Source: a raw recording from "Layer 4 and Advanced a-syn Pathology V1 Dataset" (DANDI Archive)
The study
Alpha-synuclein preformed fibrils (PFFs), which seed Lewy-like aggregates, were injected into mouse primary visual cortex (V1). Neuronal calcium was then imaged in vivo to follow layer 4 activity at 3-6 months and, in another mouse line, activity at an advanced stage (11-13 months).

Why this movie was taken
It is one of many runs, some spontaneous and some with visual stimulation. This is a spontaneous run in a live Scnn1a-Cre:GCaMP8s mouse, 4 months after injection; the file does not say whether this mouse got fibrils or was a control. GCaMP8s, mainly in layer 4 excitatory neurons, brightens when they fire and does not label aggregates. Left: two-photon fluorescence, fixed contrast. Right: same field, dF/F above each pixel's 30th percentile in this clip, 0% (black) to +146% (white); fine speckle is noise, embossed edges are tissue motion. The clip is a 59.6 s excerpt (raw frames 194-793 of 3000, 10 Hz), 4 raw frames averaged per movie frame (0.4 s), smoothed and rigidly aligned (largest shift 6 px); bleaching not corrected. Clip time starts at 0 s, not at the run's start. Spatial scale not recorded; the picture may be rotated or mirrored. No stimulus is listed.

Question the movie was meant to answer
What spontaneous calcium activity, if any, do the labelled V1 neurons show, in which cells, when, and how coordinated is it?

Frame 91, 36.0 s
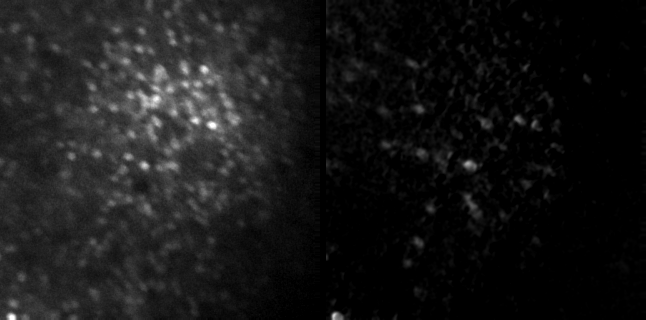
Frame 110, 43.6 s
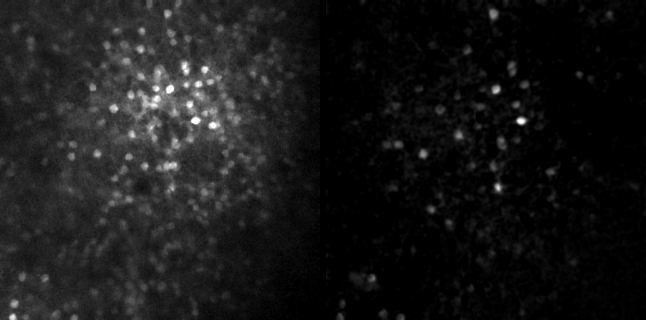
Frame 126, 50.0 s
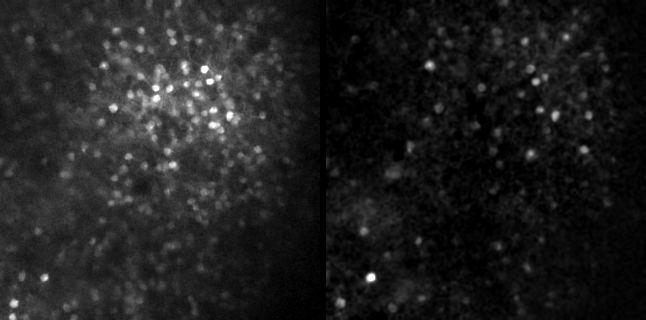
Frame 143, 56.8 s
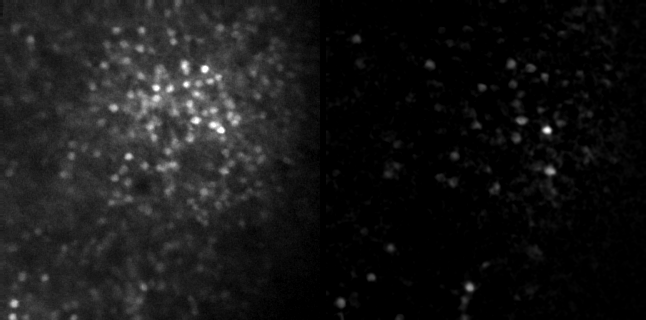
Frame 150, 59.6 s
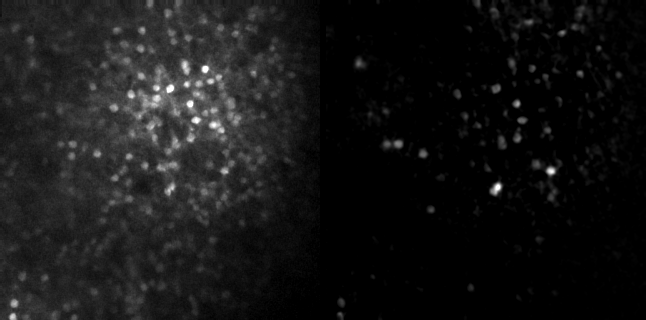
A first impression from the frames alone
Much of the 43.6 s ensemble appears to return at 59.6 s. Seen in frames: when the 43.6/44.0 s and 59.6 s close-ups are matched by soma position, about seven raised somata fall in the same places, including the cluster soma, the neuron right of it, the small soma between them, the soma(ta) below the cluster and two lower-left cells. The amplitudes differ: the pair below the cluster dominates at 59.6 s, while the right and cluster neurons dominate at 43.6 s. The notes treat 59.6 s as another scattered set and compare 43.6 s only with 13-16 s. Inference: a fixed layer 4 subset may be recruited repeatedly through shared thalamic or recurrent input. The main alternative is that both sets follow tissue motion (36-40 s and 56.4-59 s), so the focal plane may settle at a slightly different depth and brighten the same cells each time. Staggered rises in sharp frames argue partly against that. The matching was done by eye after the fact, and the reported lack of co-onset beyond chance across the field cautions against overreading it.

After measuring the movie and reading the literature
Much the same neurons brighten twice, around movement
In one recording, 12 of 21 visual-cortex cells bright at about 43 seconds dimmed and then brightened again at about 59 seconds, but the tissue also moved around both times, so a shift in focus could explain part or even most of it.

What cannot be tested comes first. There is no z-stack, structural channel or behaviour record, so the cause of this return stays open, and two tests came out against a purely neural reading.

The observation itself holds. Eight of eight somata at the listed places exceed 20% in both windows, though the list was picked by eye and one, the left of the lower pair, is largely new at the second event. Among unpicked cells, 12 of 21 raised at the first event rise again at the second, against 2% of the others. Sliding the same windows along the clip gave at most 23%. Pattern correlation is 0.58 against a rate-preserving null of -0.04 +- 0.08. It survives in 159 unclipped ROIs and in raw fluorescence, so display scaling, dF/F and frame averaging did not make it. The limits are real: raw overlap alone misses significance (p=0.09), the pair does not exceed the best shuffled pair, and the clip cuts off the second event.

It is not a private match between two moments. Parts of the pattern appear at frames 36-41 and 86-89, and shared dimming contributes. It looks like a slow change across the field, not one small assembly.

Could focus do it? Abrupt motion steps outside the events push cells toward the same pattern (mean r=0.19, 7 of 8 positive, against -0.01 in still steps, p=0.001). I had first read this as negative; the direct test reversed that. Fine texture outside every ROI returns too, and removing three such components abolishes the similarity, while an unrelated injected ensemble survives. Co-active processes could produce that texture, and movement can also drive real firing. Against depth alone, the set fades over about 4 s with little lateral movement, rises are staggered, and one shared coordinate explains only 27-70% of the variance in ten unclipped repeating cells. Depth plus ordinary firing is not excluded.

I put state-linked activity at about 50%, depth change as main cause at 35%, a fixed assembly at 10% and chance at 5%. Thalamic or recurrent input was not measured. Group activity trails motion by about 3 s only suggestively (p=0.054).

The same cells could not be followed elsewhere, and similar recurrence clearly beat shuffles in one of five other movies. The nearest opened paper, PMC8376248, already shows returning spontaneous V1 ensembles in layer 2/3; PMC5030095 covers layer 4 and locomotion, and PMC7318612 the depth artefact. What is left is one layer 4-targeted example. Fibril status is unknown, so nothing here bears on pathology.

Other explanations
1. Focus or depth change with tissue motion as the main cause (about 35%). For: motion-step pattern, returning texture, shared dimming, motion near three activation periods. Against: slow fall with little lateral movement, staggered rises, changing ratios between cells. A slow axial relaxation without lateral movement would escape these tests.

2. A fixed layer 4 assembly with thalamic or recurrent drive (about 10%). For: 12 of 21 return; pairwise r=0.52 in a group chosen for this. Against: membership and amplitude vary, and cells picked on event one were not clearly more correlated outside both events than random active cells (0.25 against 0.16 +- 0.06, p=0.07). No input was measured.

3. Chance overlap of busy cells (about 5%). For: named cells are above 20% for 22-50% of frames, raw overlap p=0.09 and the pair does not beat the shuffled maximum. Against: pattern correlation p=0.0005 and none of 66 slid layouts as high.

4. Processing. Averaging four raw frames cannot create a return after a gap of some 30 movie frames, but it blurs onset order and brief motion. The in-clip 30th percentile baseline is not the cause, since raw fluorescence differences agree (0.56); clipping is not either (159 unclipped ROIs, 0.59). The 60 s excerpt limits us to two main events, the second cut off, and the excerpt and windows were not chosen blind. A single optical plane makes the depth artefact possible. Adjacent-frame correlations of 0.95-0.99 show no duplicated frames.

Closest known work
Nearest: PMC8376248 (passages read). Spontaneous ensembles in mouse V1 layer 2/3 are present within and across sessions, tested with circular-shift surrogates, with locomotion correlations examined. Same: returning spontaneous co-activity in V1, same kind of null. Differs: layer 2/3, longer data, locomotion measured, no fibril study. Left as new: only that a similar return is seen in one layer 4-targeted movie, with cause open.

PMC5030095 (passages read): V1 locomotion responses including layer 4 excitatory cells, with no significant difference from layer 2/3. Differs: running measured, no recurring-set test.

PMC7318612 (passages read): z-motion of several microns alters apparent correlations with running in V1 two-photon data. Same: the main rival here. Differs: synaptic boutons, far smaller than somata, and a vessel channel for correction.

PMC8643497 (passages read): striatal fibril seeding raises spontaneous activity, and pairwise correlation during whisking but not when stationary, in S1 layer 2/3. Differs: area, layer, injection site and time. This mouse's treatment is unknown.

PMC5027246 (abstract only): local and thalamic sources of correlated layer 4 input in anaesthetised barrel cortex.

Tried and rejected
- Matching the field to two other movies of this mouse: failed.
- Vessel-hole ratio as depth gauge: 0.47-0.51 in all windows, uninformative.
- Sharpness and registration quality as depth gauge: no clear separation of the events from the gap.
- Regression on lateral shift, quality and speed: similarity did not fall (0.61 to 0.66), but these do not measure depth.
- Regression on texture outside ROIs: removes the effect, but may remove neuropil of the same event.
- Footprint shape as depth test: r 0.86-0.96 between events, expected under both accounts.
- My first reading that motion steps do not recreate the pattern: withdrawn after a direct test.

